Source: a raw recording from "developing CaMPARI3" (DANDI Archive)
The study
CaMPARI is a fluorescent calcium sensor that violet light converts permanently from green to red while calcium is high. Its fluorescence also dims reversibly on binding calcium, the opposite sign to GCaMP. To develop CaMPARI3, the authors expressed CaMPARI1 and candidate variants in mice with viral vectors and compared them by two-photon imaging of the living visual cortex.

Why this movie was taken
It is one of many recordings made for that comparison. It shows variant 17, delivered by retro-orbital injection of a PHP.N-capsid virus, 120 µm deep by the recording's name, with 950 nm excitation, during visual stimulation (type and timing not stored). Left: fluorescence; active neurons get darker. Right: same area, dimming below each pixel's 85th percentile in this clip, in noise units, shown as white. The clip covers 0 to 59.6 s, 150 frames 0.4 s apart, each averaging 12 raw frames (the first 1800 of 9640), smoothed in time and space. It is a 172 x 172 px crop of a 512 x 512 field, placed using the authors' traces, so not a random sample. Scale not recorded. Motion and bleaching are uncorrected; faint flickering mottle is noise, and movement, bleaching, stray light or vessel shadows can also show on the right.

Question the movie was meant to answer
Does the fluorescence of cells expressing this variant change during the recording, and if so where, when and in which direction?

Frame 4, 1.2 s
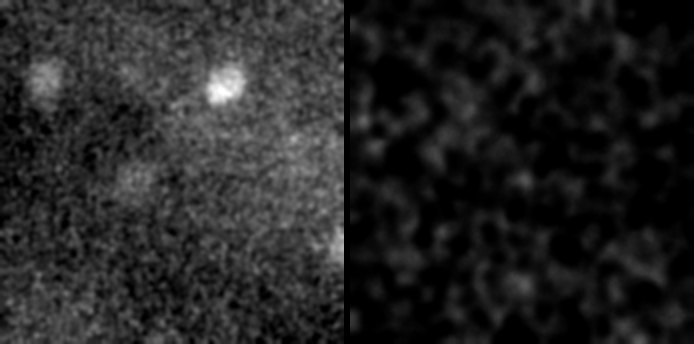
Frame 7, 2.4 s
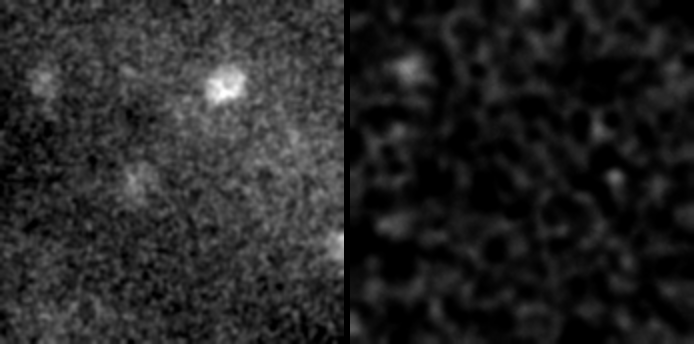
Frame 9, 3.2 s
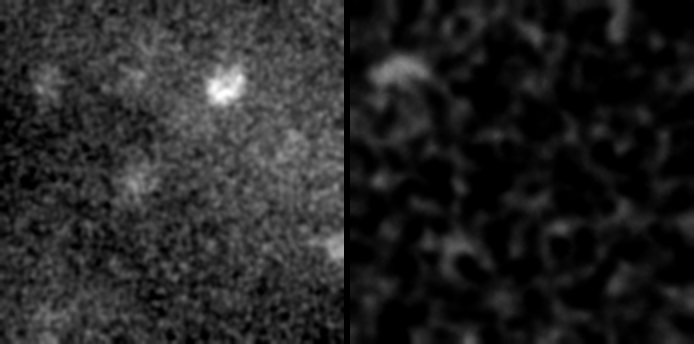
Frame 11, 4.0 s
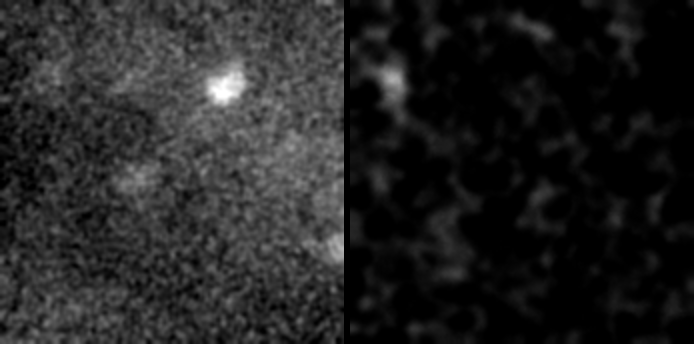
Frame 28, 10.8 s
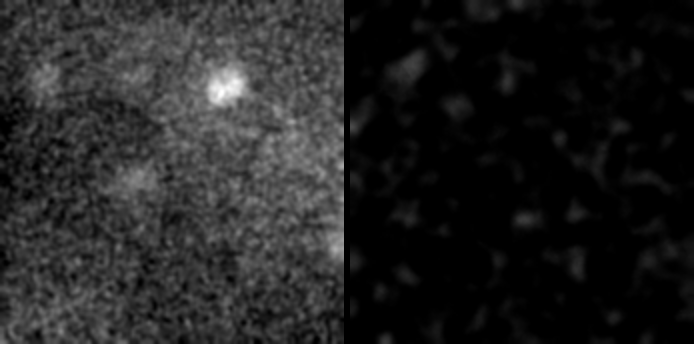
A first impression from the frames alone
One neuron almost vanishes into the neuropil glow for several seconds and then returns in place. Seen: the soma darkens from about 1.6 s, is nearly lost at 4.0-8.4 s with the strongest compact dimming near 6.4-6.8 s, and is visible again in the same place by 10.8 s. The notes put the loss at about 85% of its contrast with the glow. Known: CaMPARI's green form dims reversibly on binding calcium. Inference: sustained or repeated spiking kept much of variant 17 in its dim form. What deserves a second look is how deep and long the dimming is beside a bright neighbour that hardly changes. The cell may be unusually active, or the variant may have a large reversible response. Local focus change remains possible.

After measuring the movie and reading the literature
One cortical neuron fades for seconds, then returns
In a mouse visual-cortex recording, one dim cell loses about 60% of its glow above background for roughly five seconds and recovers in the same place over the next ten, most likely because a calcium rise dimmed its sensor, a response already known for this family of sensors.

CaMPARI's green form dims when it binds calcium, so an active neuron should darken and recover in place. The first reader saw a faint soma nearly vanish at 4-8.4 s and return. The dimming is real, but it is one event in 1 of 4 whole somata in a crop chosen to contain a dip. Its cause could not be tested: there is no z-stack, stimulus log, spike recording or calcium-insensitive control.

What is seen: the soma's brightness above its surround falls from 37.5 units in the first 1.2 s to a mean of 10.8 at 4-8.4 s, against 26.4 later. That is a 59-65% loss for every soma and ring size tried, and none of 150 background discs dropped as far. The reader's '85%' describes only the darkest frame, at 6.4 s. Recovery by 10.8 s is partial; smaller dips at 12.8 and 16.8 s delay full return to about 18-20 s. Averaging and smoothing act over under a second and cannot make such an event.

Movement is the main rival. Against it, the bright neighbour shifts at most half a raw pixel, three other whole somata do not dim, the cell keeps its shape while its profile scales to 0.39, and the rest of the field looks as usual during the dip. For it, a soma cut by the crop edge falls 15% at the same time, and an axial shift affecting one cell cannot be excluded. The cell also starts unusually bright, so an opening transient may add to the early fall.

Dips beyond background occur in 6 of 11 cells and 4 of 5 other movies, including 5 of 8 variant 17 cells. In one movie, three cells dim together every 8.0 s, as a published cycle of 4 s grating and 4 s grey would predict (inference). The cell studied here does not follow that rhythm and starts falling too early for it, so a visual cause is not supported over a spontaneous one.

A calcium rise is therefore the best explanation (inferred, about 82%). Sustained spiking is untested; slow calcium unbinding, noted for CaMPARI1, could stretch a short burst. This cell has the deepest percentage loss of 15 measured, but only the fourth largest in absolute terms, so neither it nor variant 17 is shown to be exceptional.

No CaMPARI3 paper was found. Dimming of CaMPARI in mouse V1 neurons at 950 nm is published (PMC9871923); what remains is one more example, in variant 17. The deciding test is this cell's motion-corrected trace over all 9640 frames, aligned to the stimulus.

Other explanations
1. Local focus change or axial motion, about 10%. For: faint cell, uncorrected recording, E falls 15% and correlates early (r = 0.60). A first field-match test also seemed low in the dip (0.877 against 0.899), but its reference contained the later windows; with those excluded the difference disappeared. Against: B, C and D do not fall, lateral motion is at most 0.5 raw px, and shape is kept. An axial shift lowering amplitude in this one cell without changing shape is not excluded.
2. Opening transient (laser onset, settling, bleaching) as sole cause, about 5%. For: the clip starts at raw frame 1 and A, C and E start at 143, 140 and 114% of late level. Against: a trough 60% below the late level and then recovery; in rec_15979794, also from frame 1, the dip centres at 8.6-8.8 s.
3. Vessel shadow or haemodynamics, about 2%. For: slow time course. Against: soma-shaped loss, stable ring (170.9 against 172.2).
4. Noise or display artefact, under 1% (0 of 150 null discs as deep).
5. Exceptional cell or variant: cannot tell, not established. For: A has the deepest percentage loss of 15 cells measured (62%, next 50%). Against: it is only fourth in absolute loss (17.5 units, against 56.1, 36.7 and 27.7 in rec_15979802), and faint cells give unstable percentages.

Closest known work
Nearest: PMC9871923 (passages opened). CaMPARI1 and CaMPARI2 in mouse V1, 950 nm, drifting gratings; some neurons show fluorescence decreases during stimuli, with a median peak response of -0.105 for CaMPARI1; the Fig. 4A caption says it shows example traces. Same: sensor family, area, wavelength, sign. Differs: published CaMPARI1 and 2 by local AAV injection, responses summarised over cells; the opened passages single out no deep event of several seconds. Left as new: only one example in variant 17.
PMC6202339 (passages opened): CaMPARI2; green functional imaging in V1 at 950 nm and 30 Hz (4 s grating, 8 s blank); calls CaMPARI1's calcium unbinding slow. Differs: other variants, no single-cell near-loss in the opened passages.
PMC10570384 (passages opened): mentions CaMPARI's dynamic recording ability but mainly maps activity by photoconversion.
The 2015 CaMPARI paper (Fosque et al.) was not found and was not read.

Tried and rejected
Rejected or not needed: lateral drift, blur, display clipping and noise. A ring-like look of bright cell B at frames 16-18 was tested as a focus marker; its centre-minus-rim value swings but does not track A (r = 0.16). A field-match focus test first came out against my reading and was repeated with an unbiased reference, where no mismatch remained. A shared 8 s phase was clear in rec_15979802 but not in A; agreement of the minima in phase across movies is post hoc and was given no weight. One-frame depths were replaced by 4.8 s means, which lowered the loss in other cells (for example 58% to 32% in rec_15979794). The small bump of dimming beside the soma at 6.8 s was not separately tested.
Processing: the clip averages 12 raw frames, smooths by 0.4 s and 1 raw px, and was cropped and timed to include a clear dip. Averaging and smoothing act over under 1 s and cannot create a 5 s loss confined to one soma. Selection explains why a dip is present, not its shape or size. Missing motion correction is the one step that could matter (rival 1).

